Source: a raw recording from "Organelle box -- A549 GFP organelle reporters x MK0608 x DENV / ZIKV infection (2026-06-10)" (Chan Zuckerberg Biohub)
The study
Live A549 human lung adenocarcinoma cells carrying one GFP organelle marker and one mCherry virus reporter are filmed uninfected or infected with dengue or Zika virus, with MK-0608 (an inhibitor of viral genome replication) or its solvent DMSO.

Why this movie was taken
It is one of 16 fields of the Zika-infected, DMSO-treated condition (well C4); the companion conditions are uninfected with DMSO, uninfected with 30 uM MK-0608, and Zika with 30 uM MK-0608. Top left: GFP-SEC61B, an endoplasmic reticulum marker (maximum projection, possibly not the cells' whole depth). Top right: label-free phase, one plane. Bottom left: mCherry pAL17, a Zika translocation sensor; from general knowledge, not the record, such sensors are ER-anchored and move to the nucleus when cut by the viral protease. Bottom right: merge, GFP green, mCherry magenta. Spinning-disk confocal, 0.352 µm per pixel. Four frames, at 0, 6, 12 and 18 h after the first; filming began a few hours after virus was added, dose not given. Cells can move, divide or detach unseen between frames. Gamma 0.7, fixed contrast; the brightest parts can saturate. No bleaching, drift or focus correction. Fields of one well may overlap and are not independent replicates. Nobody chose this field for what it shows.

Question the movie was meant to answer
In Zika-exposed cells without the antiviral, do the distribution of the sensor, the ER marker and the cells' appearance change over 18 h, and if so in which cells and when?

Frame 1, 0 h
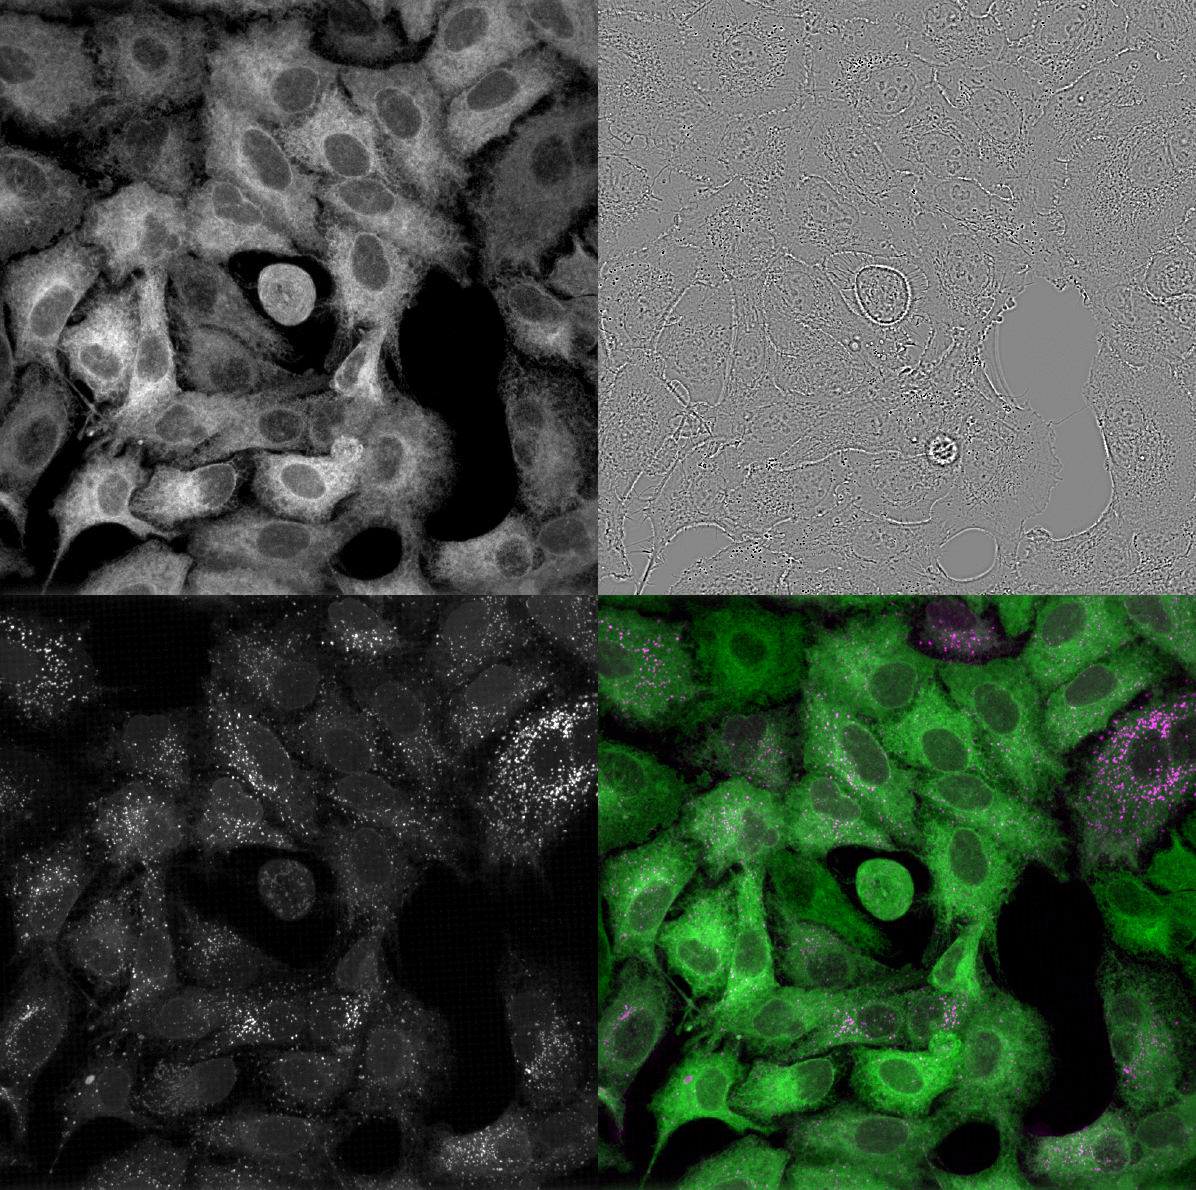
These A549 lung cells form a nearly confluent sheet in which the endoplasmic reticulum (ER) is both the cells' protein factory and the site Zika would take over. SEC61B, a subunit of the ER translocon, marks that membrane. In other work, Zika's RNA is translated at the ER into a polyprotein cut partly by the viral NS2B-NS3 protease, and replication compartments form by remodelling ER membrane, often next to the nucleus. The sensor should report that protease by releasing mCherry to the nucleus; MK-0608, absent here, would block genome replication.

At this early stage most cells look unremodelled: SEC61B fills a fine network out to the cell edges and rims smooth oval nuclei, with no dense juxtanuclear mass standing out. The sensor is mostly in cytoplasmic puncta, plentiful in some cells and nearly absent in others, probably reflecting uneven expression and perhaps mCherry accumulating in lysosomes. Many nuclei already carry a faint, even sensor signal, so a later response must exceed that baseline, cell by cell. One central cell has rounded up with retraction fibres and no dark nucleus, probably in mitosis, while a small granular body beside another cell may be a dying-cell remnant. Neither identifies infection, and which cells are infected cannot yet be told.

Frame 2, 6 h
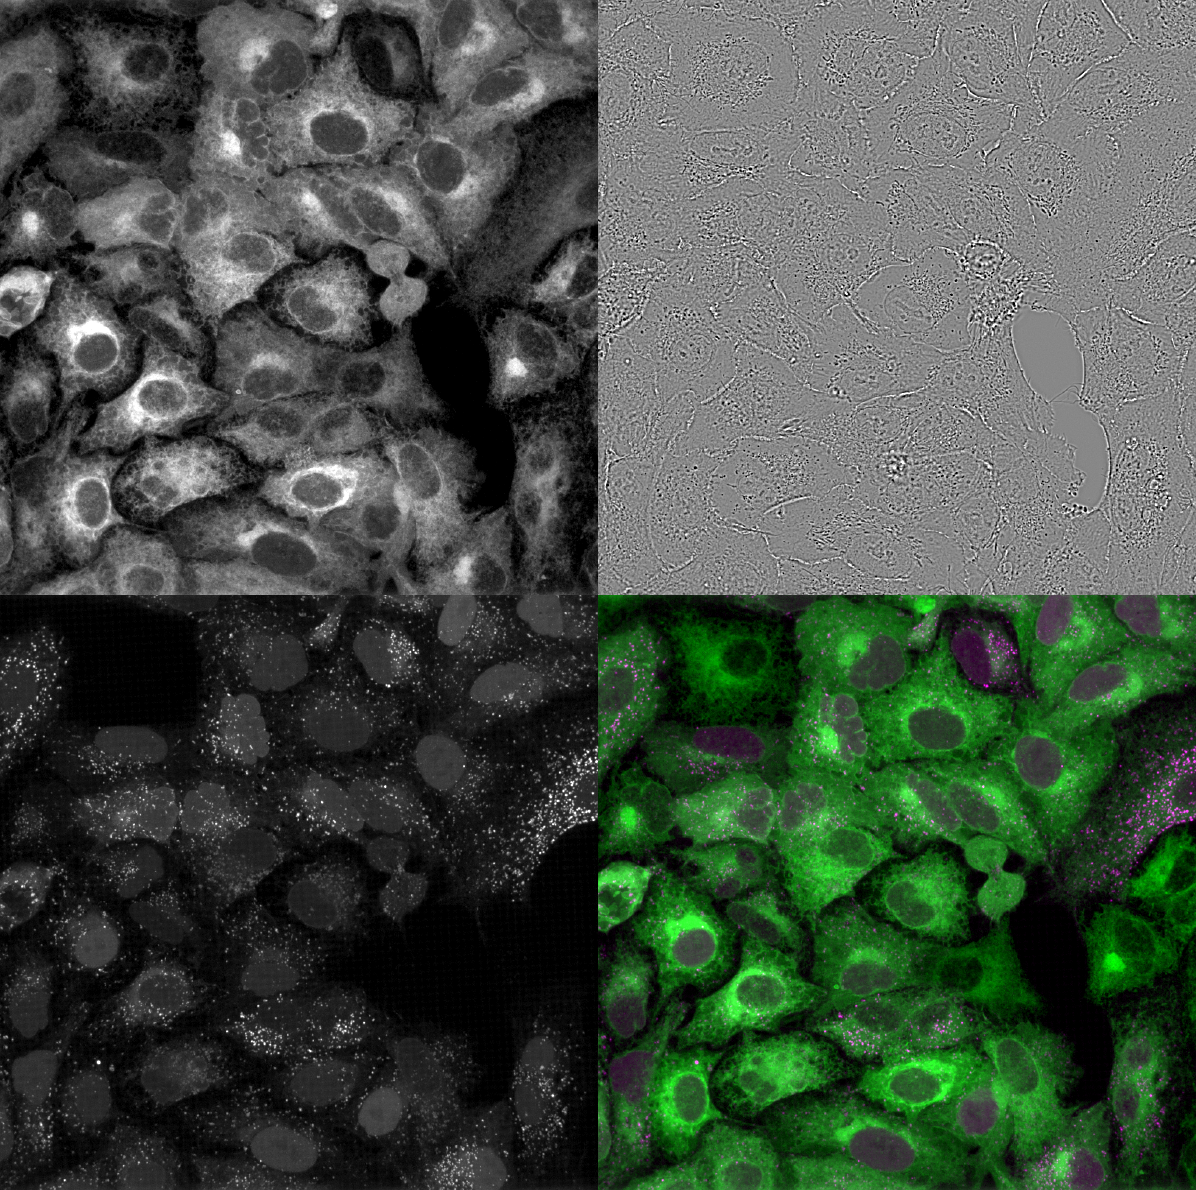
Many cells have now reorganised their ER, and many nuclei have gained sensor signal, as expected if Zika is translating its polyprotein and its protease is active. SEC61B, fairly even before, is concentrated into a dense cap or compact mass against the nucleus in cells across the sheet, while a thinner network still reaches the edges. This probably reflects ER membrane gathering where replication compartments form, though the marker cannot resolve them. Some masses sit in the hollow of an indented or lobed nucleus, perhaps pressing on it, but a few nuclei were already lobed.

Sensor mCherry fills many nuclei evenly, above the earlier baseline, while puncta persist. The response is uneven: the large puncta-rich cell keeps a diffuse ER, and one cell beside the gap has a compact ER mass but almost no sensor, so a dark nucleus does not rule out infection. Which change came first is hidden within the six hours. Two small rounded bodies joined by a neck are probably daughters in cytokinesis, so division continues.

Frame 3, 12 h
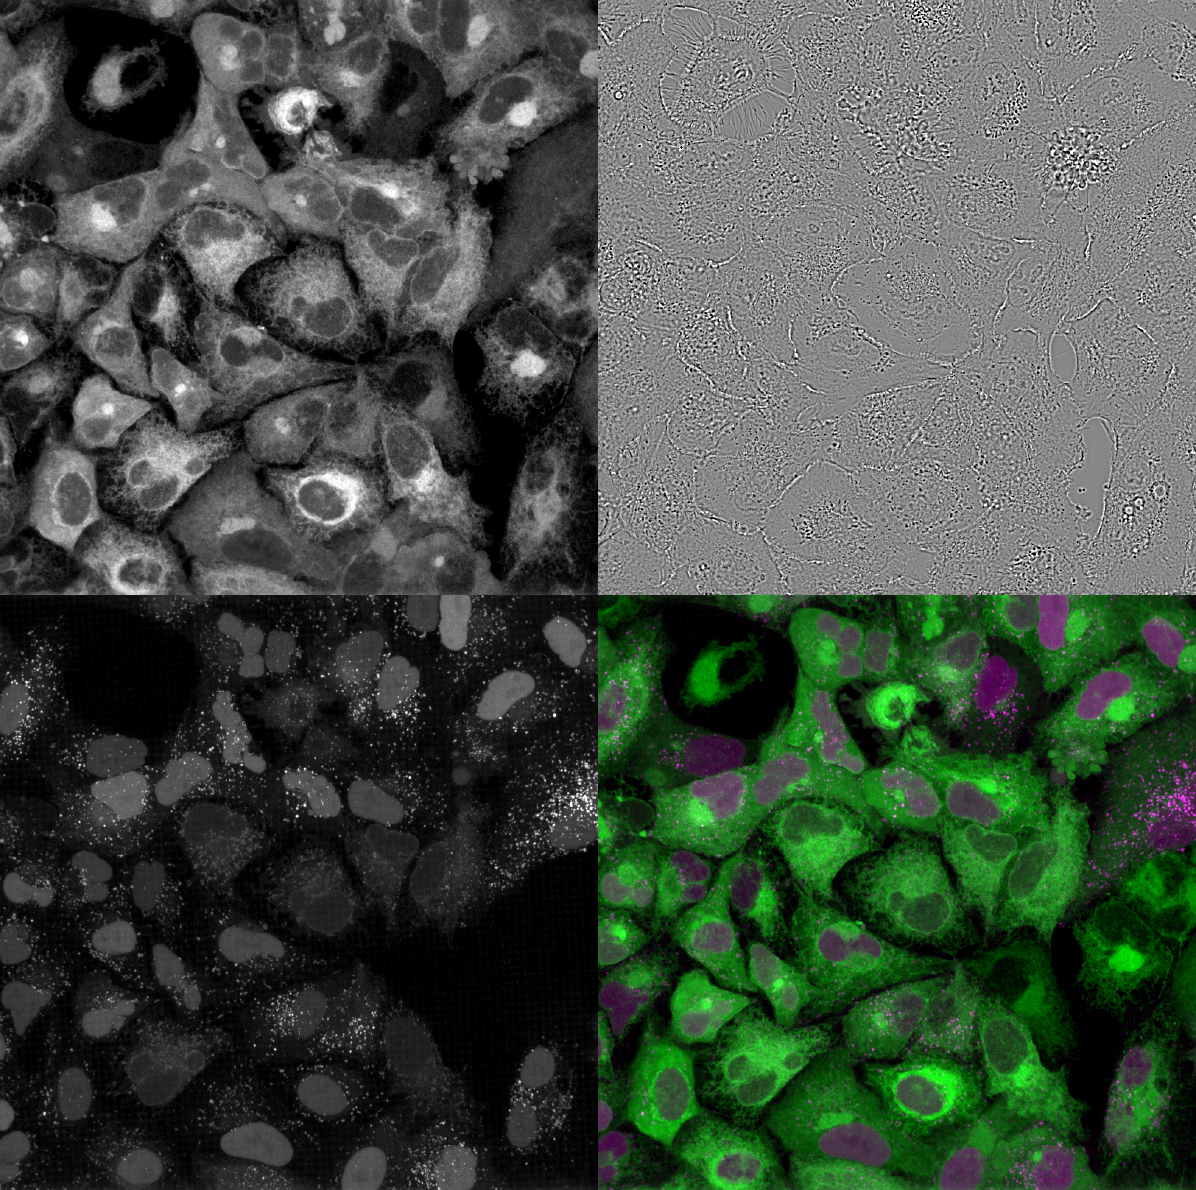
The Zika-type response has deepened and spread, and a few cells now look damaged. More cells have drawn SEC61B into one compact mass beside the nucleus, often in the hollow of a kidney-shaped or lobed nucleus, which suggests that the packed ER is deforming it. In responders whose nuclei can be followed, nuclear sensor mCherry is about 1.3 to 2.3 times its 6 h level, consistent with continuing protease cleavage, though rising expression could contribute. The large puncta-rich cell has joined them: its nucleus, dark at 0 h, now holds about three times that early signal although its ER stays diffuse, so the two readouts need not change together.

Cells remain out of step: several central cells keep reticular ER and dim nuclei, so they may be uninfected or at an earlier stage. Two of them, now flat, are probably the daughters seen dividing. The sensor-dark cell by the gap keeps its mass.

One nearly sensor-negative cell has gathered its ER into a dense mass beside the nucleus and pulled its body in, leaving a clear margin crossed by radial fibres; retraction alone does not show that it is dying. Nearby, a cell has rounded up with ragged, condensed ER, and a cluster of blebs has appeared elsewhere, probably from dying cells. Virus-induced death is plausible, but these frames cannot establish the cause.

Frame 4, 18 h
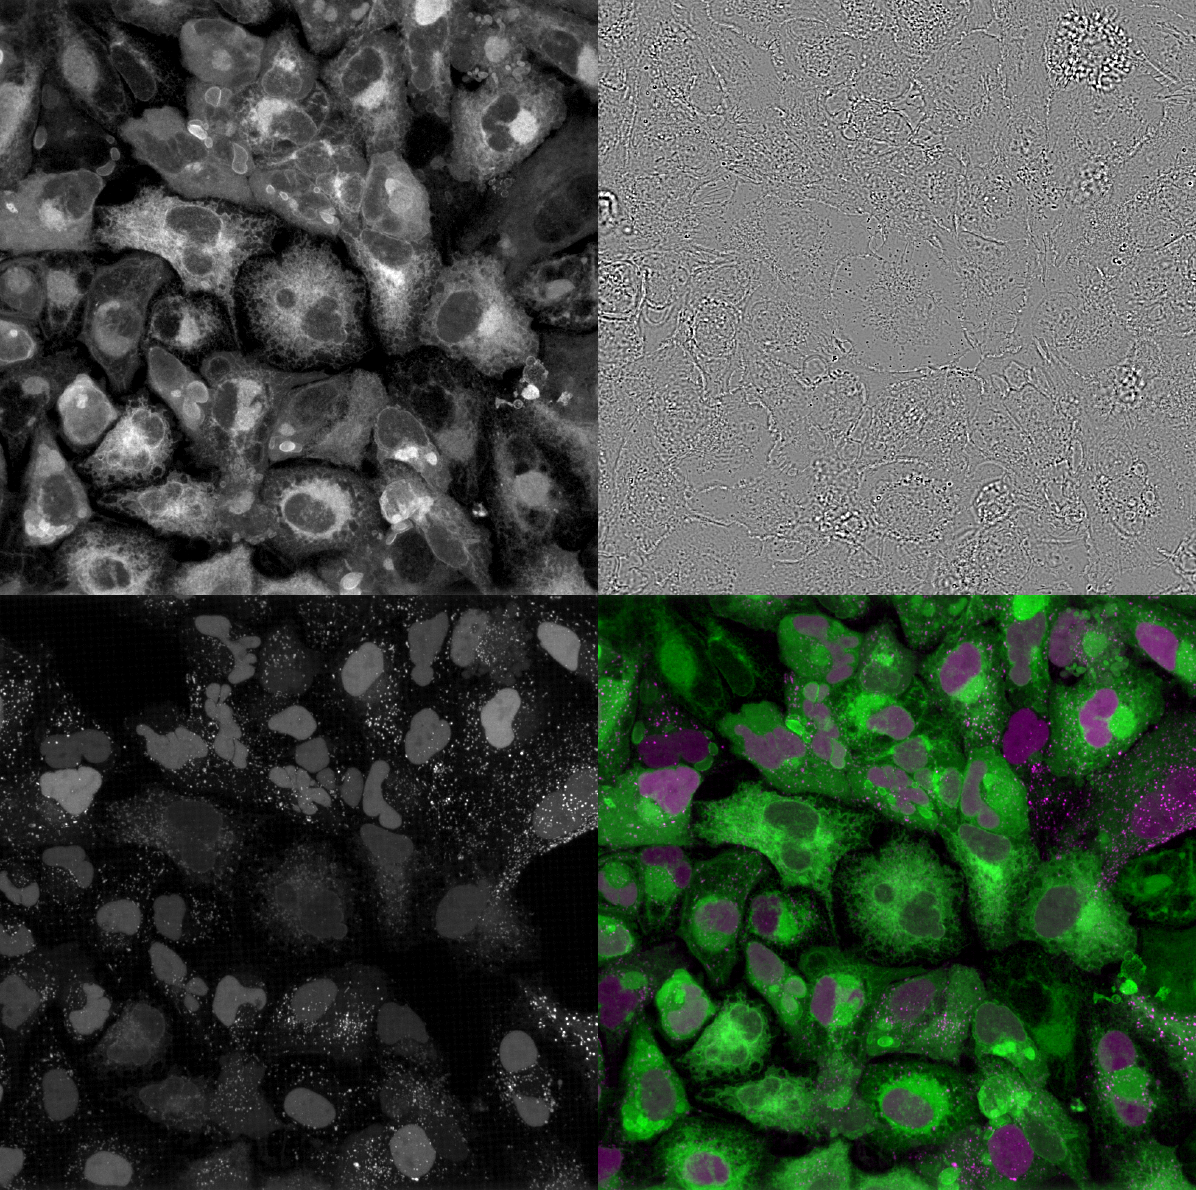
Infected-looking cells now progress more by structural distortion than by further sensor entry: in responders whose nuclei can be followed and that still look intact, nuclear mCherry ranges from unchanged to about 40% higher. Beside the earlier blebbing area, one cell's nucleus has become deeply notched around its compact SEC61B mass, the best support yet that packed ER deforms the nucleus. Nearby nuclei are multilobed among small SEC61B-rimmed bodies, and their cell borders are hard to trace, so overlap or fusion is possible. Round compartments in a lower reticular cell have an envelope-like rim and carry nuclear-level sensor, so they are probably nuclear lobes or micronuclei.

Two central holdouts, probably the sister cells, now seem to be starting the response: their ER is denser on one side and their nuclear sensor has nearly doubled. The two other central holdouts keep reticular ER and unchanged, dim nuclei. The large puncta-rich cell still has diffuse ER, and its nucleus has gained little more.

Damage continues. Near the notched cell, SEC61B-filled blebs have erupted from what was probably a strong responder with compact ER; mCherry spreads into the blebs, and the adjoining nucleus holds little more than half its likely earlier signal, as if contents were leaking. Bright SEC61B fragments lie where the sensor-dark cell stood by the gap, so it probably died. The retracted sensor-negative cell may instead have spread again, since flat sensor-free cells, one with a broad SEC61B mass, occupy its place. Without the control fields, viral causation remains an inference.

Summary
Zika is an RNA virus that in other work makes its proteins and copies its genome on ER membrane; here SEC61B follows that membrane and the sensor should follow the viral protease. At 0 h most cells had a reticular ER, smooth oval nuclei and mainly punctate sensor, with faint nuclear signal in many. By 6 h many cells had gathered SEC61B into juxtanuclear caps or compact masses, and many nuclei had gained sensor, so both responses arose within the first interval. By 12 h both had strengthened and spread, many nuclei were lobed around ER masses, and a few cells were retracting, rounding or blebbing. By 18 h the sensor rose only modestly further in established responders, while nuclear distortion and SEC61B-rimmed bodies became more prominent and another cell blebbed. Responses were unsynchronised: of a central group that kept reticular ER and dim nuclei, two cells began to respond by 18 h and two did not. Cell division probably continued early on, and some cells probably died.

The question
Yes, in many but not all cells: the sensor, the ER and the cells' appearance all change. The 0 and 6 h frames show the onset of nuclear sensor gain (about 1.5- to 2-fold in traced nuclei) and ER compaction across the sheet; the 12 h frame shows clear strengthening and the first damaged cells; the 18 h frame shows further distortion. Central cells respond late or not at all, and the large puncta-rich cell gains nuclear sensor by 12 h with diffuse ER. Six-hour gaps hide the order of events and make many cell identities uncertain. This movie alone cannot show the cause, but companion fields point to infection: in two uninfected fields, one with and one without MK-0608, compact ER masses became fewer and no strong nuclear sensor response appeared, whereas a second field of this well resembled this one. In two Zika fields with MK-0608, ER masses and bright nuclei were sparse until 12 h and clear at 18 h, suggesting delay rather than full prevention. These few fields are not independent replicates of every condition.

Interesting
1. Nuclei fold around compact ER masses (6 to 18 h). The masses may push on the nucleus, or rearranged cytoskeleton may shape both: in A549 cells Zika replication vesicles cluster at the microtubule-organising centre, and a microtubule cage surrounds them and the nucleus (PMC13288479). The association is clear, the cause uncertain, and some nuclei were lobed at 0 h and in uninfected fields. Lamin, centrosome and double-stranded RNA labels, frequent imaging and brief microtubule disruption could separate these.

2. ER compaction and sensor entry can separate: the cell by the gap had a mass but little sensor at 6 and 12 h, a retracted sensor-negative cell had one at 12 h, and the puncta-rich cell showed the reverse at 12 and 18 h. Low sensor expression probably explains the first two. I am fairly confident of the mismatch. NS3 staining of the same cells, plus an uncleavable sensor, would test it.

3. The late responders may share a history of recent division. Two central holdouts are probably the sisters dividing at 6 h, and a third lies where the rounded cell stood at 0 h. The sisters' nuclear sensor nearly doubled between 12 and 18 h as their ER gathered, which could mean later infection, slower progress after mitosis, or chance. Confidence is low; frequent imaging with viral RNA or NS3 staining would help.

